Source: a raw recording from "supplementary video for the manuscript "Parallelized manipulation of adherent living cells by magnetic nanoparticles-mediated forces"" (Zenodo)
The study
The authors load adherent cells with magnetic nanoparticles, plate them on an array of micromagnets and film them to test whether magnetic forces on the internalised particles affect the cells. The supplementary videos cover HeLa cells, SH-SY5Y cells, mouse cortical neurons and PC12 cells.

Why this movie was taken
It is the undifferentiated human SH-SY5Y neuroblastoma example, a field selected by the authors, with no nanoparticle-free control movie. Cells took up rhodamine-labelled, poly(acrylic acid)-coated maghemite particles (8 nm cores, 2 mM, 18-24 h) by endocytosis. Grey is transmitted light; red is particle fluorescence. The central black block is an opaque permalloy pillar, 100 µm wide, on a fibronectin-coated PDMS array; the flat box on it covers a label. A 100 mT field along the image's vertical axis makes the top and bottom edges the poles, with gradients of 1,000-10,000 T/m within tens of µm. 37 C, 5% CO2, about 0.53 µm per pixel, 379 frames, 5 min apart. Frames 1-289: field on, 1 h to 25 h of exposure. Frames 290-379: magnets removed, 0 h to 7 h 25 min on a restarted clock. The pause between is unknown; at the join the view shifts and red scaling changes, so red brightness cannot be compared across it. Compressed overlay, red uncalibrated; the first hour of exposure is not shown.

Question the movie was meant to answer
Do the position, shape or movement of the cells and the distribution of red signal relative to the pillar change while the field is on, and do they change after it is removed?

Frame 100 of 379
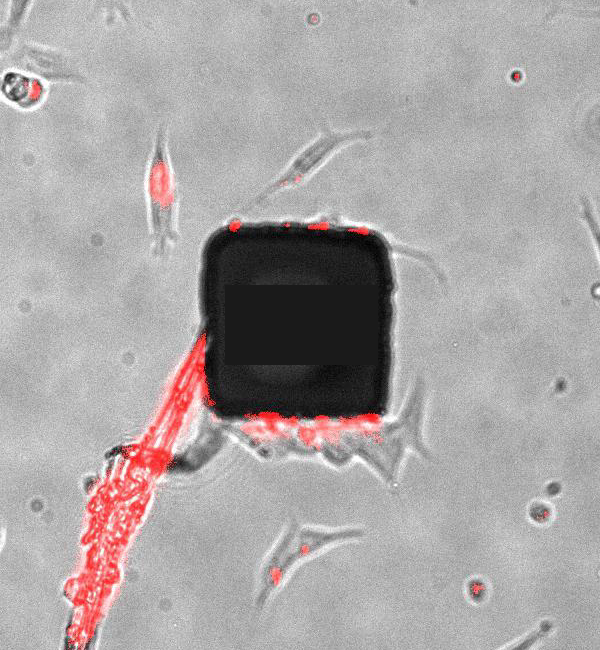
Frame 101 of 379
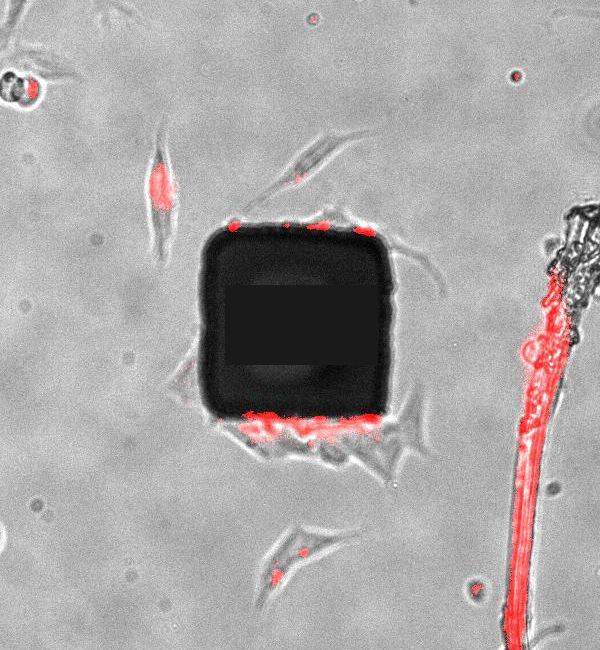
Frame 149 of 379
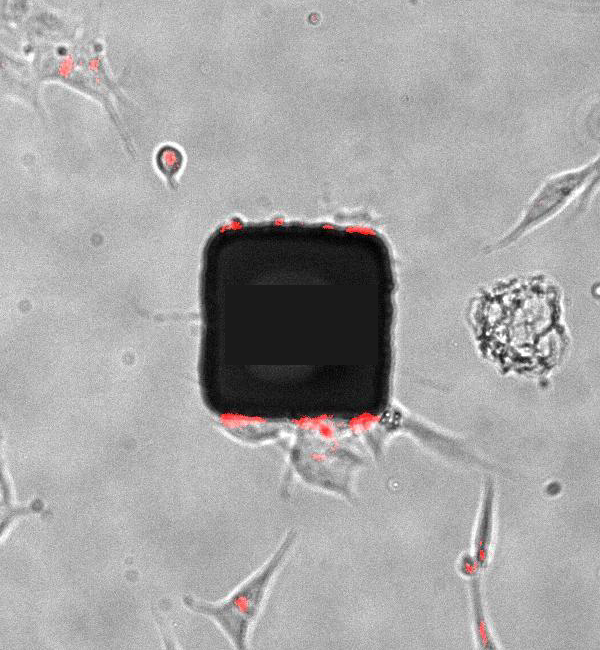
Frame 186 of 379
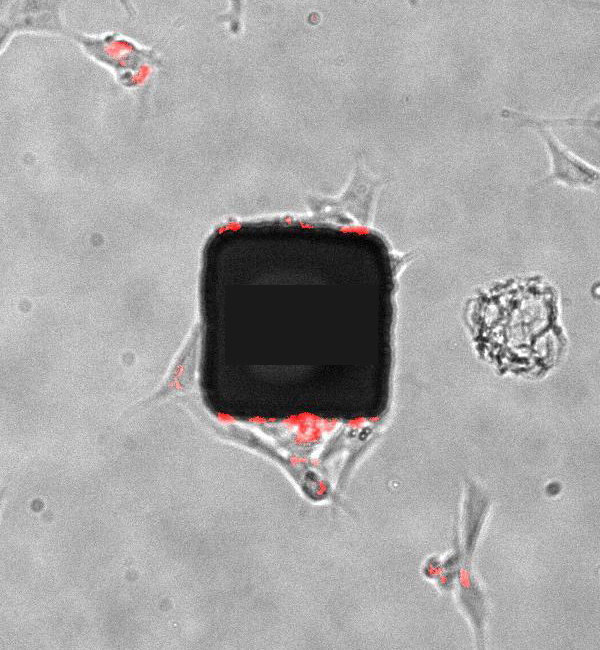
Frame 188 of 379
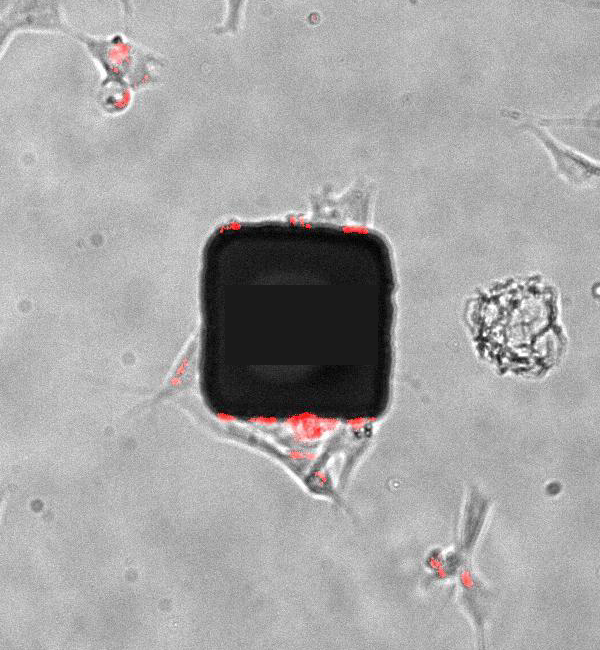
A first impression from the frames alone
A rounded cell loses most of its label in one step while a label-poor body stays behind and later elongates. Seen: label fills the rounded cell at frame 130. At 135-136 most of it leaves for the pole corner about 30 µm away, and the remaining body keeps its place, briefly elongates and then rounds on a stalk. Inference: the magnet may have pulled off a cargo-rich cell fragment, or a loaded daughter, leaving a responsive remainder. Cargo-selective removal from a surviving cell would be unusual. No furrow is seen, and whether the remainder kept a nucleus is unknown.

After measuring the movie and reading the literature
Cell splits and its loaded part is captured
In one event, a rounded nanoparticle-filled cell separated into two cell-sized bodies, probably by dividing, and within five minutes the more heavily labelled body moved to the magnetic pillar while the lightly labelled one stayed for about 100 minutes before ending up there too.

The relocation is real; its cause is not settled. No nuclear marker, faster imaging or particle-free control exists, and this is 1 event in 1 movie.

A heavily labelled cell near the upper-left pole corner rounds at frame 119. Between 135 and 136 most of its displayed label leaves, and a haloed red body 19 um wide appears at the corner about 31 um away. Red area in what remains falls from 226 to 51 um2 without meaningful image shift. The remainder keeps its place, elongates for about 25 min, then rounds on a stalk.

Two things were missed. First, separation starts before 135. The dark ring outlining the ball measures 12.7-13.8 um to frame 130 and 10.1 um at 131-132, about half the volume, with a flatter body and processes visible too. Total area and halo diameter do not fall then, as overlap would predict. By 135 the object is two-lobed with a notch. Second, the remainder is not left as a free survivor: it is at the same corner at 156, with a weaker halo and dark spots, and gone at 164, just after a fibre crosses.

I favour division along the viewing axis (about 55%). The one dividing cell measured as a control goes from a 13.8 um ring to a 10.1 um daughter. The upper daughter, barely attached, would then be pulled to the pole while the lower re-spread. The paper describes loosely attached cells and tens of piconewtons per loaded cell at 10 um; a free body needs far less (inference).

Several results go against this. The ball stayed round for about 60 min, longer than the control. One body had processes at 131 while the other was round, unlike the control daughters. The later round remainder has rings of 11.1-12.7 um and more than half the ball's volume. These fit two stacked cells (about 27%), as do the two red patches and lobes in earlier frames and the rounded neighbour that left a spindle cell at 20-21. A torn fragment (about 10%) is less likely because the lump is cell-sized and separation came first, but the lump shrinks to a residue and the pillar may hide part of it.

Widefield projection could hide a doublet, and refocusing could shrink a ring; neither could move a body 31 um. Cargo inequality cannot be measured because red saturates and tracks grey level. Unequal nanoparticle inheritance is already published, and cell capture is the paper's own result. What is left as new is one unreplicated example combining them, if it was a division.

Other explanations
1. Two closely stacked cells, one heavily and one lightly loaded, that were never one cell (about 27%). FOR: before frame 83 a diffuse red mass plus a punctate patch in a second lobe, and at 36-44 a separate leading body with its own red cluster; a rounded neighbour left a spindle cell at 20-21; the products together look larger than the ball; the two bodies behave differently at once from 131. AGAINST: one outline from 88 to 130; the ball's ring matches the one mitotic cell measured (12.7-13.8 vs 13.8 um).
2. Magnet pulled a cargo-rich fragment (cytoplast) from a surviving cell, one of the first reader's two options (about 10%). FOR: label on the pillar side at 133-135; the lump shrinks from 115 to 54 um2 visible by 141; remainder is large. AGAINST: separation into two bodies precedes departure by about 25 min; the lump is cell-sized, and part may be hidden by the opaque pillar; estimated whole-cell force is far below the about 25 nN rupture figure in a review, though a thinned bridge could part at less.
3. Dying or blebbing cell breaking up (about 7%). FOR: remainder rounds, then looks granular and is lost. AGAINST: active processes at 131-140.
4. Display, projection, focus or excerpt artefact (about 1% for the relocation). Widefield projection hides vertical overlap and could make a doublet look like one cell, or a refocus look like ring shrinkage; this bears on the explanation, not on the relocation. Saturating overlay and compression distort red intensity. The green-channel bodies and registration rule out a false relocation.

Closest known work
Nearest opened: PMC7555211 (opened): the same movie and the general capture of loaded cells; what is left as new is only the single event of a split with one part taken before the other. 
PMC7671523 (opened, passages): states that unequal nanoparticle inheritance by daughters has been repeatedly observed; same if this is division, but no magnet removing a daughter in the passages read. 
PMC5962660 (opened, passages): review of force-mediating particles in neuronal cells; gives about 25 nN for membrane rupture; no captured daughter found by my keywords. 
PMC8946034 (opened, passages): review of micromagnet manipulation; my keywords found no division or detachment case. 
PMC8836802 (abstract only): unequal lysosome inheritance in human neural stem cells; no magnet. 
PMC13475681 (abstract only): unequal recycling-endosome inheritance in human neuroblastoma cells; no magnet. 
PMC7423972 (abstract only): mitotic rounding mechanics.

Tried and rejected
Integrated red as a cargo budget: rejected because R saturates and red excess follows the grey level. Halo-peak radius sizing: noisy on elongated bodies; it showed no drop at 131 and a remainder above half volume, reported as evidence against. Area segmentation of the control division: merged with a neighbour, not used. Dark-ring fitting used instead; its fits at 134, 135 and 327 failed, and it was chosen after seeing the images. Drift, splice or fibre as cause of the relocation: rejected. Tracing to frame 1 to prove one cell: ambiguous.

